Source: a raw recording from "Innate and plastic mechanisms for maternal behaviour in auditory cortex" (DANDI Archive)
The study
The authors image calcium in excitatory or inhibitory neurons of the auditory cortex of female mice while playing tones, recorded pup distress calls and calls morphed faster or slower. They ask how much of the cortex's sensitivity to pup calls is innate, and how experience with pups and oxytocin shape it.

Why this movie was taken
It is one of many recordings made before and after virgin females co-housed with a mother and litter first retrieve pups; retrieval was tested every 12 h. This mouse (NV50, C57BL/6) was imaged 24 h before first retrieval and still classed as naive. Prototypical calls (with the most common inter-syllable interval) and non-prototypical calls were played; the session name lists j1a and j3a (non-prototypical) and j8a (prototypical). Sound times are not stored. One grey panel: in vivo two-photon imaging of a calcium indicator (not named) in excitatory neurons; cells brighten as calcium rises with firing. 3.9 frames per s; 59.14 s excerpt (raw frames 711-944 of 1220). Running mean of 3 frames (0.8 s), slight spatial smoothing, fixed contrast, enlarged 1.5-fold; no motion or bleaching correction. Scale not recorded; the view may be rotated or mirrored. Not chosen for its content; it may be uneventful.

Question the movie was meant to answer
Which excitatory neurons, if any, change in calcium during the period when pup calls are played, and when and how strongly?

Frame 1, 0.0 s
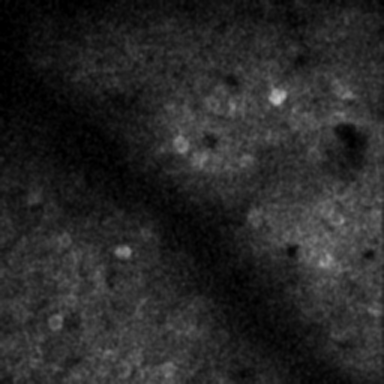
Excitatory neurons of the auditory cortex are at low activity here, with most cell bodies barely standing out from the neuropil, the mesh of axons and dendrites around them. When these cells fire, voltage-gated channels let calcium in and the indicator brightens, then fades over roughly a second as calcium is pumped out. Sound reaches them through the auditory thalamus and local recurrent input, while inhibitory neurons, unlabelled here, keep firing sparse.

Several somata appear as rings, as expected when the indicator fills the cytoplasm but not the nucleus. Two others, one on each side of the broad dark band, are bright and filled; they may be firing, or may simply hold a lot of indicator, including in the nucleus, and one frame cannot separate these. The dark band is probably the shadow of a surface vessel whose blood absorbs light, so neurons beneath it are hidden rather than silent. The smaller dark holes are probably vessels in cross-section or unlabelled cells.

The experiment asks whether this naive female's neurons already respond to pup calls, and whether they favour the prototypical syllable rate, before she begins retrieving pups. Without sound times, a transient can be placed in the session but not tied to a particular call.

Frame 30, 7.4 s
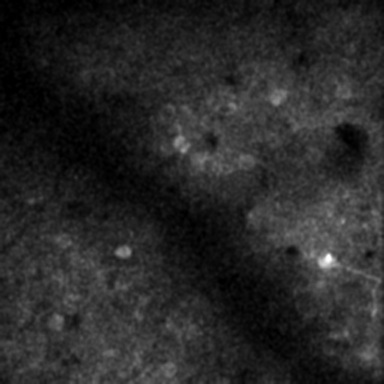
A few excitatory neurons fire in brief, separate episodes while most of their neighbours stay quiet. The two filled cells flanking the vessel shadow fade by 2.6 s, and the lower one almost disappears into the neuropil. The upper cell then brightens from about 2.8 s together with a cell near the top edge of the field, both peaking at 3.6 s; the lower cell follows about half a second later and peaks at 4.1 s. The first note left open whether they were firing or just heavily labelled; these swings show that much of their brightness is calcium. Their near-coincidence suggests shared input, perhaps a sound, but spontaneous network activity would look the same.

The top-edge cell and the lower cell then clear their calcium. The upper filled cell instead lifts again at 4.9–5.4 s, so it probably fires a few more spikes, and a ring neuron at the edge of the field across the shadow gives a small transient near 5.6 s.

From about 6.9 s a different neuron, beside a small vessel, fires, and by 7.4 s its soma is strongly lit and a thin neurite runs from it. This is probably a dendrite filled with calcium by back-propagating spikes, though an axon is possible. The branch beyond the bend was already lit by 2.6 s, so it may belong to another cell.

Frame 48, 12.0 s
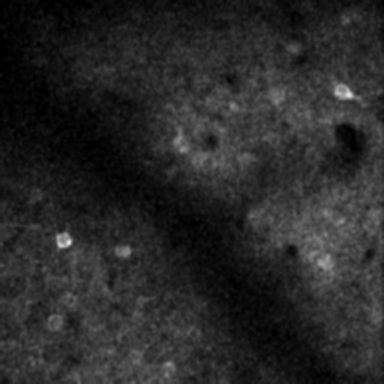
Activity spreads over a handful of excitatory neurons in staggered, mostly modest episodes. The neuron beside the small vessel peaks at 8.2 s, then dims over about 2 s as calcium is pumped out and buffered. Its neurite fades along with it, which fits spike-driven calcium entry along a process of that cell. The filled cell across the vessel shadow, still above its resting level, rises slightly at 8.2 s and again at 9.7–11.0 s, so it probably keeps adding a few spikes before it dims by 12.0 s. The top-edge cell fires again around 10 s, as does a ring neuron close to the cell beside the small vessel.

A neuron above the rounded vessel brightens at 8.2–9.0 s and falls back. By 12.0 s it fires again, and a short process beside it lights up. Across the vessel shadow, a neuron that was barely visible at 11.3 s becomes a sharp ring at 12.0 s, so calcium has risen in its cytoplasm around an indicator-poor nucleus.

These last two rises start within about a quarter of a second of each other and could share an input, perhaps a call. However, the upper neuron's earlier episode had no clear counterpart in the ring neuron, so the two are not consistently coupled. Spontaneous firing explains this equally well.

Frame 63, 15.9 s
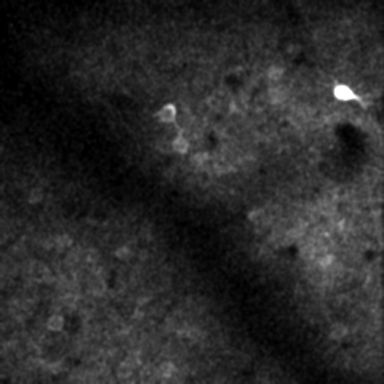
Two excitatory neurons on the same side of the large vessel's shadow fire almost together at the end of this interval. The neuron above the rounded vessel first completes the burst it began at 12.0 s, peaking at 12.5 s and losing about half its signal by 13.6 s. It lifts again at 14.6–15.1 s, then jumps to display saturation between 15.4 and 15.9 s, so it fires in steps of increasing strength with calcium never fully cleared between them. Its process brightens with the last jump, probably because a burst of spikes drives calcium into both soma and neurite.

In the same 0.5 s, a neuron undetectable at 15.4 s appears as a ring, with a thin process running toward a dimmer cell. That contact is only apparent and does not show a synapse. The small vessel profiles change slightly too, so a focus shift may help reveal this ring, though it hardly explains the other cell's jump. A short isolated neurite beyond the cell beside the small vessel also lights up near 15.4 s and cannot be assigned to a soma.

Across the shadow, the ring neuron from 12.0 s peaks at 12.3 s, fades mostly within a second and does not rejoin, which weakens the idea that it shares a consistent drive with the upper neuron. A call or local recurrent activity could cause the new pairing.

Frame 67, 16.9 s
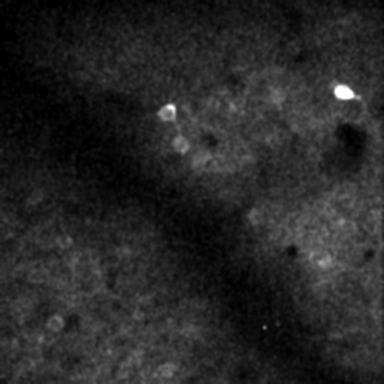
Both excitatory neurons that fired together keep their calcium raised for another second, while almost no other cells join them. The ring neuron keeps climbing past 15.9 s, peaks at 16.4 s and has lost about a third of its signal by 16.9 s. This fits a short train of spikes adding calcium faster than pumps remove it and then stopping, and a focus shift alone would hardly explain it. The neuron above the rounded vessel stays saturated, so any further rise or early decline in its soma is hidden.

The thin processes of both cells fade by 16.9 s while the somata remain bright. Thin neurites can clear calcium faster because they have more membrane per volume, but tissue drift is an equally good explanation: the dim cell below the ring loses its dark nuclear centre at the same time.

That dim cell does not brighten with the ring neuron, so they show no sign of shared firing.

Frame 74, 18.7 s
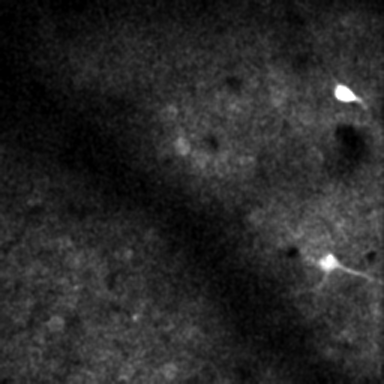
Firing passes to a neuron beside the small vessel near the large shadow's edge, probably the cell that fired around 7.4 s. It barely stands out from the neuropil until 18.2 s, brightens faintly at 18.4 s, then jumps by 18.7 s as two thin processes light up. The abrupt rise suggests a burst of spikes, with back-propagating spikes probably carrying calcium entry into its dendrites. A slight tissue shift at 18.7 s may help reveal the processes, but hardly explains the soma's jump.

The ring neuron does not sustain its firing: its calcium falls steadily from 16.9 s, nearly to background by 18.7 s. Its partner above the rounded vessel dims slightly until 17.4 s, then recovers to saturation by 17.9 s and its process reappears, so it probably fired again. The pair therefore separates after a shared onset.

The new burst follows that recovery by nearly a second, with few neighbours joining, so nothing here marks a population-wide response to a call.

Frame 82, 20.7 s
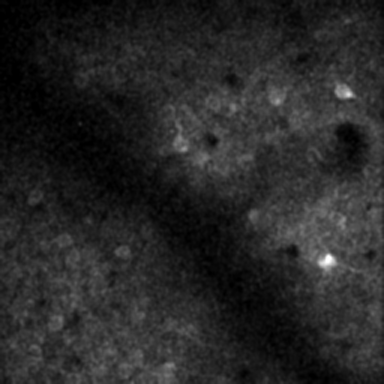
Both active excitatory neurons stop firing hard and clear their calcium, and no new strong burst replaces them. The neuron above the rounded vessel holds near saturation until 18.9 s, its bright area shrinks by 19.5–19.7 s, and by 20.7 s it is well below saturation though still above its neighbours. Its spiking probably ended around 19 s, after which pumps and buffers outpaced calcium entry. The cell beside the small vessel peaks around 18.9–19.5 s. Its downward process is lost by about 20.0 s and its longer one is only a trace by 20.7 s, while the soma stays bright. Faster clearance in thin neurites would fit.

By 20.5–20.7 s, however, many faint somata sharpen into rings on both sides of the large vessel, and a curled process appears beside the middle vessel. Such widespread sharpening with little added brightness points to a small focus shift rather than a population response to a call, and that shift may also exaggerate the loss of processes. A modest brightening in a cell near the upper neuron remains ambiguous for the same reason.

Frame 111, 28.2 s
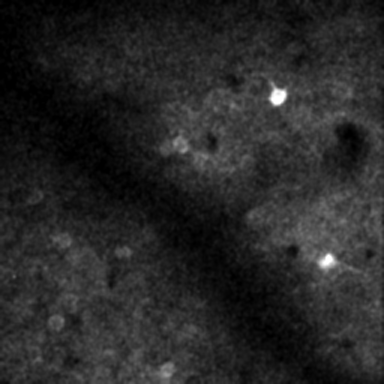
Two excitatory neurons on the same side of the shadow fire strong bursts one after the other, after about 5 s in which calcium mostly drained from the active cells. The neuron above the rounded vessel falls to a faint ring by 23.3–24.6 s and stays quiet. The cell beside the small vessel dims until 23.6 s, lifts slightly at 24.3–24.6 s, then jumps to saturation from 26.4 s, peaking at 26.9 s. The same two processes light up as at 18.7 s, which strengthens the view that both are its dendrites, filled by back-propagating spikes. By 28.2 s the downward one is lost and the longer one is faint while the soma stays bright, again fitting faster clearance in thin neurites.

Meanwhile, across the shadow, calcium rises at 22.3–23.0 s in a structure at the very edge of the field, with several thin processes radiating from it, while the ring neuron touching it hardly brightens. This is probably a second neuron lying mostly outside the field.

The upper filled cell, whose slight brightening was ambiguous at 20.7 s, remains a dim ring through 26.9 s, then climbs to saturation at 27.9 s and a process appears from its soma. The cell beside the small vessel is already declining, so the bursts are staggered. Most other cells stay near baseline, so any call here would be engaging very few cells; spontaneous firing is equally plausible.

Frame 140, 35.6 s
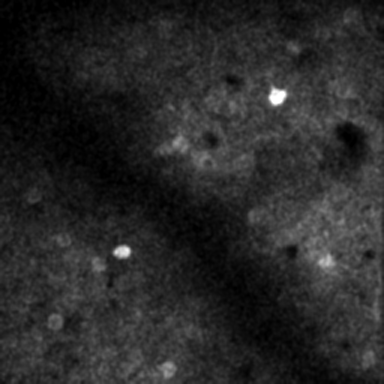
Excitatory neurons keep taking turns, and several fire repeatedly rather than once. The upper filled cell that saturated by 28.2 s loses more than half its signal by 29.4 s and is faint by 33.0 s. It fires again from 33.5 s, more strongly, saturating by 33.8 s as several short processes light up around the soma. These are probably proximal dendrites carrying back-propagating spikes. They fade by 35.6 s while the soma stays bright. The top-edge cell brightens with it at 33.8–34.3 s, with a thin beaded process visible between the two, so they may share an input or be physically connected.

The cell beside the small vessel fires two more bursts, saturating at 32.3 s and again at 33.8 s with its long process lit, then falls close to its resting level by 35.6 s.

Across the shadow, the structure at the field's edge brightens first, from 28.7 s, with processes radiating from it; the ring neuron touching it follows about half a second later, peaks near 29.7 and 31.0 s, and is only modestly raised by 33.0 s. Their different timing suggests two cells. The filled cell on that side saturates by 30.7 s, dips by about a third at 34.3 s and climbs back by 35.1 s. Repeated spiking probably sustains it, since slow decay could not produce that recovery.

Up to five cells are raised together near 34 s, but their onsets are spread over seconds, which argues against one population-wide call response and not against sparse responses to different calls.

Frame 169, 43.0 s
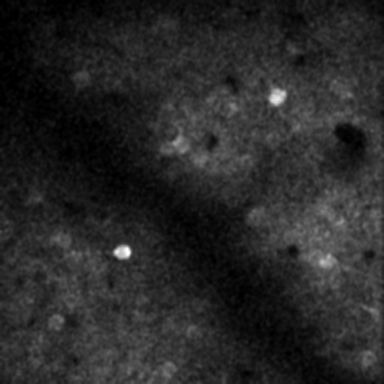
Two excitatory neurons keep firing in repeated bursts, and a few others join briefly. The upper filled cell dims by 36.9 s, saturates again at 38.4–39.4 s, falls by 40.2 s, then saturates once more at 41.5–42.5 s as short processes light up around its soma, and it has dimmed by 43.0 s. The filled cell across the vessel shadow dips at 36.4 s, rises to a peak at 38.1 s, declines to less than half of that by 42.5 s and jumps back by 43.0 s. These repeated rises strengthen the case that spiking keeps its calcium high, since slow decay alone could not produce them.

Around 37.4–38 s a ring neuron beyond the upper margin of the shadow, silent until now, fires a clear transient that loses half its height in about a second, and a blurred soma near the top of the field brightens with it. The top-edge cell lifts slightly at 38.7 s, and the cell beside the small vessel gives a moderate transient at 41.0 s. The sharp rise and smooth decay of the new ring's signal point to firing, although a focus shift may contribute to the blurred soma.

The two filled cells are both high at 38.4–39.4 s, but at 41.7 s the upper one peaks as the other sinks, so they do not share a consistent drive. Each may follow different calls, or simply fire spontaneously.

A short neurite lights up below the filled cell near 38.1 s and cannot be assigned to a soma. Other faint somata come and go as the vessel profiles change, probably from small focus shifts.

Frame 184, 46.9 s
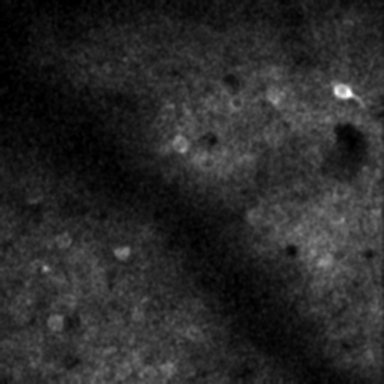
The neuron above the rounded vessel, probably the one that fired from 12 to 19 s, resumes firing after a long quiet spell, while the two previously active cells clear their calcium. It remains a faint profile through 46.1 s, then by 46.9 s becomes a bright ring with a thin curved process. A burst of spikes probably drives calcium into the soma and, by back-propagation, into a dendrite.

The cell that burst at 41.7 s fades steadily to a dim ring by about 45.6 s. The filled cell across the vessel shadow stays bright until 44.3 s, drops sharply by 45.1 s and keeps dimming. That prompt fall further supports spiking, rather than slow clearance, as the cause of its prolonged brightness.

A small bright spot on that side at 46.9 s may be a neurite or bouton. Other somata sharpen or change shape slightly, suggesting a focus shift, which cannot readily explain the upper neuron's jump. Recruitment remains sparse, so a call-driven response and spontaneous firing are still indistinguishable.

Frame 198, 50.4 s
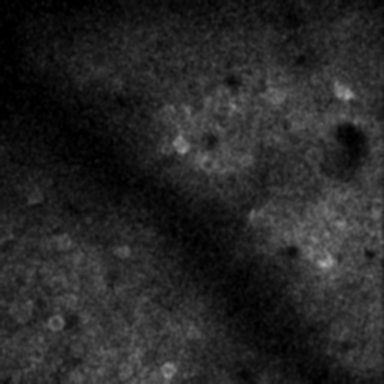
The neuron above the rounded vessel fires a second, stronger burst before it stops, and the ring neuron on the same side of the large shadow, probably the one that was its partner at 15.9 s, joins it briefly. The upper cell first peaks at 47.1 s and dips at 47.6 s; its calcium then climbs until its dark nuclear centre is lost to saturation at 48.1–48.6 s, falls steeply by 49.9 s and is only modestly above background by 50.4 s, as expected once spiking ends and clearance dominates.

The ring neuron is barely visible at 47.4 s, bright at 48.1–48.6 s, less than half as bright by 49.2 s and nearly gone by 49.9 s. The same thin process seems to run toward the dimmer cell below. Its rise coincides with the upper cell's second burst and not its first, so this repeated pairing modestly supports an occasional shared input, possibly a call, though the two differ in onset and duration and chance remains possible.

The filled cell across the shadow keeps dimming. Rings sharpening there, while the dim cell loses its nuclear centre, probably reflect a focus shift.

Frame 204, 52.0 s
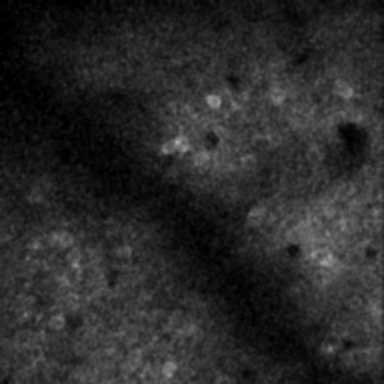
A previously quiet excitatory neuron on the same side of the large shadow as the neuron above the rounded vessel probably begins to fire, while that earlier bursting cell goes on clearing its calcium. The new cell cannot be told from neuropil until about 51.2 s, is faint at 51.5 s, and by 51.7–52.0 s is a compact, well-filled soma. A rise over about half a second fits a few spikes, blurred by the running mean, and remains well below the saturating bursts seen earlier.

A focus shift probably contributes. Over the same frames, a ring neuron across the shadow blurs, other faint somata gain outlines, and small bright spots appear there. For that reason, the brightening of a small profile touching another bright soma near the shadow's edge could be either firing or a cell or process moving into the plane. The new cell brightens more than these, so calcium entry is the likelier main cause. Its onset comes more than 2 s after the earlier pair peaked, so it does not look like part of that event.

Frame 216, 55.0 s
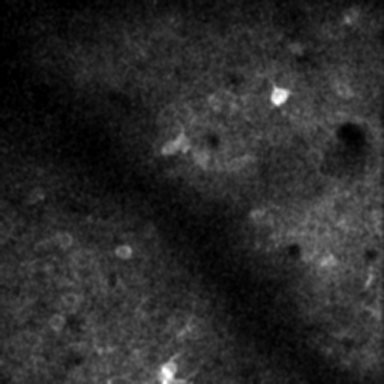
Excitatory neurons on opposite sides of the large vessel's shadow fire in turn, while the cell that brightened at 51.7–52.0 s dims in two steps to a faint ring by 54.5 s. That loss fits a few spikes followed by calcium clearance.

Across the shadow, the ring neuron at the field's edge fires alone, rising by 53.0 s, peaking at 53.5 s and dimming by 54.3 s. Light then returns from 54.3 s, strongest by 54.8–55.0 s, but it comes mainly from the structure touching that ring at the very edge of the field, and thin processes radiate from it. The ring itself barely changes then, so this is probably a second neuron, lying mostly outside the field, rather than a second burst of the first.

On the other side, the upper filled cell, probably the one that burst at 41.7 s, begins to brighten at 53.8 s and climbs over more than a second to just reach saturation by 55.0 s, its tapering process suggesting calcium entry into a proximal dendrite. This is slower than its earlier jumps, as a more drawn-out train of spikes would give. The top-edge cell brightens with it from 54.3 s, and the filled cell across the shadow gives a small rise near 54.0 s.

Other rings and isolated neurites sharpen too, suggesting a focus shift. The staggered onsets still favour sparse recruitment over one shared call response.

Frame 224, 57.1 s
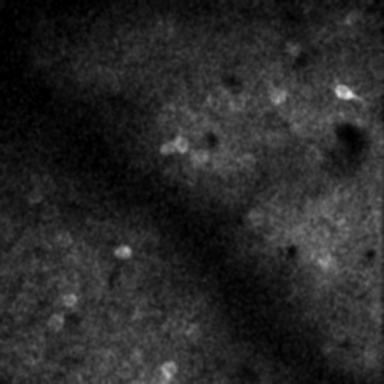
Calcium passes through several excitatory neurons within about 2 s, ending with a new burst in the neuron above the rounded vessel. That cell remains a faint profile through 56.6 s, then becomes a bright ring by 56.8 s and fills further by 57.1 s, with a tapering process lit. Spiking probably drives calcium into the soma and, by back-propagation, into a proximal dendrite.

Its neighbour, the upper filled cell, peaks at 55.3 s and falls to a dim ring by 57.1 s. Across the shadow, the ring neuron at the field's edge does now rise a second time, peaking at 55.8–56.1 s after the structure touching it has begun to fade. The radiating processes are lost by about 55.8 s, but an isolated neurite elsewhere vanishes too, so a focus shift may contribute.

The filled cell on that side fires clearly, more than doubling its signal from 55.0 s to a peak at 56.1 s, and a ring neuron near it, quiet until now, rises about fourfold above neuropil between 55.8 and 56.6 s and loses half of that rise within about 0.5 s. Both time courses look like calcium transients and exceed what focus does to their neighbours. The top-edge cell is raised as well, peaking near 55.8 s.

About five cells are therefore active together, but their onsets spread over roughly 2 s and cells this active often overlap by chance, so this is no clear sign of a shared call response.

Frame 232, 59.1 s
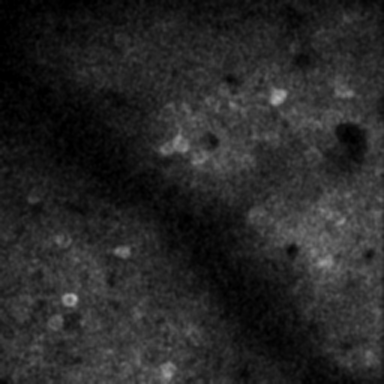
The neuron above the rounded vessel ends its burst within a second, and its neighbour, the cell that saturated near 55 s, fires again. The first cell peaks at 57.1–57.3 s, is clearly dimmer with a shorter process by 57.9 s, and is only a faint profile by 59.1 s as calcium is cleared. The neighbour is dim at 57.3 s, bright by 57.9 s, peaks at 58.1–58.4 s and then declines. The two cells have now alternated for about 4 s, which argues against a common drive; inhibition between them is possible but untested here.

Across the shadow, a ring neuron almost lost at 58.4 s becomes a bright ring by 59.1 s. Vessel profiles sharpen too, so focus contributes, but an adjacent ring cell barely brightens, making firing the likelier main cause. The filled cell's dimming from 58.9 s could be clearance or focus.

Over the excerpt, a small set of neurons fires repeated strong bursts at staggered times. Without sound times, none can be assigned to a pup call.

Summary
Excitatory neurons of auditory cortex receive sound through the thalamus and recurrent input. Their spikes open calcium channels, the indicator brightens, and here the isolated transients lose half their height in about 0.4–0.9 s. About a dozen cells fire, several of them in repeated, mostly staggered bursts, while most neighbours stay near baseline.

The neuron above the rounded vessel fires around 8.7, 12–19.5, 47–49 and 57 s. A ring neuron on its side of the vessel shadow joins it at 15.9–16.9 and 48.1–48.9 s. The cell beside the small vessel fires around 8.2, 18.7–19.5, 26.9, 32.3, 33.8 and 41 s. The upper filled cell, already bright at 0.0 s, bursts around 3.6, 28, 34–36, 39, 42, 55 and 58 s. The filled cell across the shadow bursts at 4.1 s, repeatedly from 30.5 to 44.3 s, and at 56.1 s. At the field's edge, a ring neuron (29.7, 31.0, 53.5 and 56 s) and a structure touching it (22.8, 29 and 55 s), probably a second neuron with radiating processes, follow different time courses. Others fire once or twice, including rings at 12.3 s, at 37.9 s, and at 56.6 and 59.1 s. Processes often brighten with their somata, probably by back-propagating spikes. Small focus shifts make the weaker changes uncertain.

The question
The movie answers this partly. It shows which neurons change, when, and roughly how strongly: a handful rise from near background to display saturation, which hides their true peaks. The frames at 16.9 s (ring neuron and saturated partner), 35.6 s (both filled cells) and 59.1 s (one ring) show different cells active, and 50.4 s shows most of them dim.

It cannot say whether calls caused any rise, or whether prototypical calls were favoured, because sound times are missing. No population-wide response appears: at most five of the eleven main cells are raised together, no more than independently timed cells would give, and the neuropil varies by only about 2% with no regular rhythm. This does not exclude sound responses. In awake rat auditory cortex a sound typically drives fewer than 5% of neurons strongly at any instant [PMC2214813], and population calcium imaging misses most isolated spikes [PMC8060029], so the dim cells need not be silent. Sparse responses to individual calls and spontaneous firing remain equally possible, and one naive session cannot show what is innate.

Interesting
1. The ring neuron fires only twice, about 32 s apart, both times while the neuron above the rounded vessel is bursting; the latter also fires without it at 8.7, 12 and 57 s. Their traces correlate (about 0.6), better than at any shifted alignment within the excerpt, but this rests on two events and many pairs could be compared. In an excerpt of the same field with only prototypical calls, neither cell fires strongly, so the pairing could not be retested. They may share an occasional input; confidence is low. Shuffled event times across the full recordings, aligned to sound, would test it.

2. The filled cell across the shadow stays above its resting level for over 13 s, but falls to about half or less of its peak at 36.4 and 42.5 s and recovers within a second. This is better read as a series of bursts than one sustained response, perhaps a distinct firing type or a reply to successive sounds. Confidence that calcium drives it is high; the cause is unknown. Targeted electrical recording during silence and calls would help.

3. Thin processes often fade before their somata, as at 16.9 and 28.2 s. Faster clearance in dendrites could explain this, but drift out of focus could too, and a faint process drops below the neuropil sooner while saturation hides the soma's own decline, so confidence is low. Fast volumetric imaging with a calcium-insensitive marker and unsaturated somata would separate them.

